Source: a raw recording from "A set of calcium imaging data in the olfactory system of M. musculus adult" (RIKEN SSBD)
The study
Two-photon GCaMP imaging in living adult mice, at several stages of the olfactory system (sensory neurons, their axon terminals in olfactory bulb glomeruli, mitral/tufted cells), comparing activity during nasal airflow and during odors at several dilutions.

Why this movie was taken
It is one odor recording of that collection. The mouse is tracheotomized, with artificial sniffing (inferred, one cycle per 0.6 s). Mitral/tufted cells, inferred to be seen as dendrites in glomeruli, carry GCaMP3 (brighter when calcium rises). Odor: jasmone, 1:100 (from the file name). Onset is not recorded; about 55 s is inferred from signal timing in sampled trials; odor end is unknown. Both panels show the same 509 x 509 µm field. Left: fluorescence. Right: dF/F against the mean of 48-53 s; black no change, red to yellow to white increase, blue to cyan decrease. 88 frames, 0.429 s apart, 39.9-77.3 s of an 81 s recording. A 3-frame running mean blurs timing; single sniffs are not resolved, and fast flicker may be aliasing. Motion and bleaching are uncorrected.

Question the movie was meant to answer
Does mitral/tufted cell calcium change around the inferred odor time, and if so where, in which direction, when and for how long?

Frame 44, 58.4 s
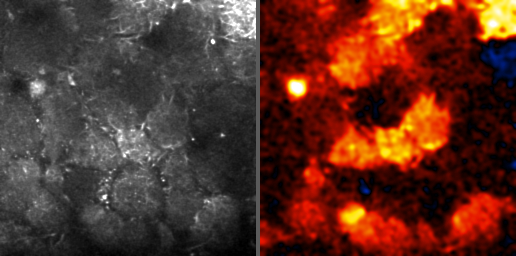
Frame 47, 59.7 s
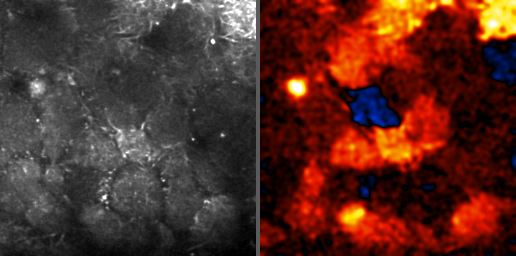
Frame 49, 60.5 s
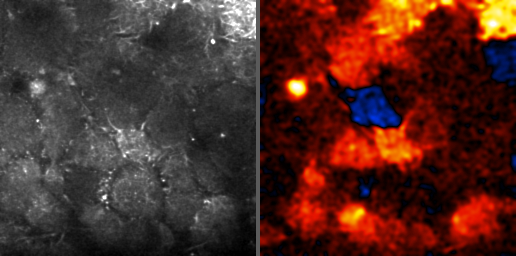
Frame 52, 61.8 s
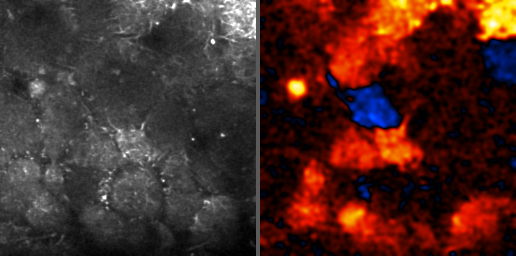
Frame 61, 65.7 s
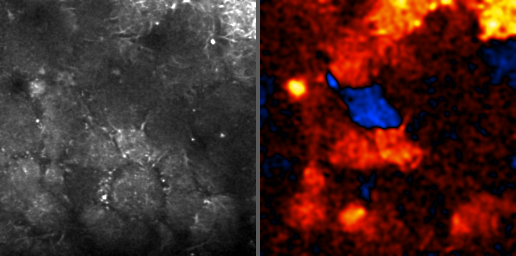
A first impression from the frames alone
Suppression deepens steadily straight through the apparent end of the odor. Seen: this glomerulus peaks with its neighbours, reaches rest at 58.4 s, then falls below reference to its own borders. The dip is about 8% at 59.7 s, 15% at 65.7 s, 20% at 67.8 s and 21% at 77.3 s. Almost all excitation in the field collapses at 67.8-69.1 s, yet the suppression shows no relief at that time. Inference: lateral inhibition driven by the glomeruli that collapse should ease when they fall, so it is a poor explanation. Better candidates are sensory axons that stay silent (depolarization block or deep adaptation removing airflow drive) or a slow inhibitory state inside the glomerulus. The repeat recordings show the same early crossing, so noise and bleaching are unlikely. A seconds-long state that ignores odor offset, in a strongly excited glomerulus, is the most unusual result here.

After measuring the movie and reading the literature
An odor quiets one glomerulus beyond its offset
During a strong smell, one cluster of nerve-cell branches in the mouse olfactory bulb first lights up, within about four seconds falls darker than its resting level, and is still dark about ten seconds after most of the field switches off, in three of three recordings of the same field.

A glomerulus is a knot where sensory axons sharing one receptor meet the dendrites of mitral and tufted cells. The cause of what follows is untested: no axon imaging, blank trial, airflow-off recording or drug is available.

Jasmone lights up many glomeruli here. One central, punctate glomerulus peaks with them at 56.7 s, is back at rest by about 59 s, and then goes darker than before the odor, reaching -33, -30 and -26% at 74-77 s in three of three recordings of this field. That is 14-18 baseline standard deviations, and late maps repeat at r = 0.97-0.98. Fine dendrites leaving it and a bright process beside it dim too. A quiet neighbour keeps its brightness and texture, and drift is at most a quarter pixel, so bleaching and focus are poor explanations. Frame averaging cannot make so long a dip.

The first reader was right that the dip shows no clear relief when most excitation collapses at about 67.5 s, but wrong that it deepens steadily. It decays with a time constant near one second, creeps, and is flat after 70 s. A further step of 7-8 points at the collapse shrinks to about 2 with full surround subtraction, to 5 with half, and to none or 1.2 points of relief with 1.5 times. Light spilled from neighbours is likely part of it.

The lack of relief argues against fast lateral inhibition from the glomeruli that switch off, but two adjacent glomeruli are bright again soon afterwards. I lean (about 40%) to lost sensory drive: resting brightness falls over trials while the dark level stays at 0.160, 0.158 and 0.154, like a floor, and suppressed mitral/tufted calcium usually accompanies reduced glutamate input. Several results count against it. The bright process shows no floor. The onset peak does not shrink over trials. Other fast-fading areas simply relax, although offset rebounds were almost confined to fast-fading blocks (26 of 27, 21 of 23, 15 of 16; mostly one glomerulus). Nerve block in rats left spontaneous mitral/tufted firing unchanged. A slow inhibitory or intrinsic state within the glomerulus is nearly as likely (about 35%).

The source paper could not be found; the file name ties the recordings to its Figure S4A-B. The nearest paper opened, PMC8059884, already reports adapting, biphasic and suppressive glomeruli with short odors; what remains is one strongly excited glomerulus that drops below rest and stays there about ten seconds past offset: a new case of a known kind. Imaging its sensory axons for minutes, with airflow on and off, would decide.

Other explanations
1. Slow inhibitory or intrinsic state within the glomerulus (GABA-B, after-hyperpolarization after a strong burst), about 35%. For: needs no sensory silence; points (iii) to (v) above; smaller undershoots follow offset in S (-13 to -16%), SE (-9 to -12%) and top right (-9 to -13%). Against: equally or more excited neighbours (S, top right) stay excited during the odor. 
2. Lateral inhibition from other glomeruli, about 15%. For: G falls while neighbours are active; E and W are bright again from about 69-74 s and could sustain it; long-lasting inhibition is not excluded; a surround weight of 1.5 leaves up to 1.2 points of relief in one trial. Against: no clear relief when most of the field collapses. This disfavours only fast inhibition from the glomeruli that switch off. 
3. Receptor-level inhibition by lingering jasmone, about 5%. Against: G is first strongly excited. 
4. Bleaching, drift, focus or blood-flow dimming, about 5%. Against: stable ring and left glomeruli, drift at most 0.25 px, borders that follow cells, recovery between recordings (late 0.160 to next start 0.228). 
Processing: the 3-frame mean blurs about 1.3 s and cannot make a dip lasting over 15 s; undocumented detector offset scales percentages but not the sign; the excerpt ends at 77 s, so recovery is unseen. Scattered light could make much of the raw step at the collapse, not the dip.

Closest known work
Nearest: PMC8059884 (opened in passages), glutamate and calcium imaging in M/T glomeruli. Same: adapting, biphasic and suppressive responses; suppression mostly accompanied by glutamate below baseline, attributed to possible sensory adaptation (citing Lecoq 2009), receptor inhibition or loss of external tufted drive. Differs: odor presentations of a few seconds. Left as new, from passages read: one strongly excited glomerulus crossing below rest during the odor and holding about 10 s past its end. 
PMC4585128 (opened in passages): 30 s odor reduces later responses for minutes by peripheral adaptation; tests responses, not resting level. 
PMC11908152 (opened in passages): M/T glomeruli whose responses drop at high concentration, tied to sensitivity, explained by bulbar inhibition. 
PMC3578271 (opened in passages): OFF and inhibited responses in juxtaglomerular cells; precedent for E's rebound, other cells. 
PMC3166066 (opened in passages): nerve block leaves spontaneous M/T firing unchanged; against the favoured cause. 
PMC7335155 (opened in passages): mixture antagonism in sensory neurons; distant. 
Lecoq 2009 and Inagaki 2020: not read, known only as cited in PMC8059884.

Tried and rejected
Steady deepening: rejected; fast decay, creep, then flat. Relief at the collapse: none raw or at surround weights 0.5 and 1; at most 1.2 points at 1.5. Real extra drop at the collapse: undecided, depends on weight. Fading order predicts recovery order across the map: tested on 166-187 blocks; rebounds are confined to fast blocks (rho -0.50 to -0.57) but many fast blocks relax, so rejected as a rule. Bleaching, drift, focus: not supported. Repeated frames, saturation: no. Shrinking onset response: no. Source paper: not found.

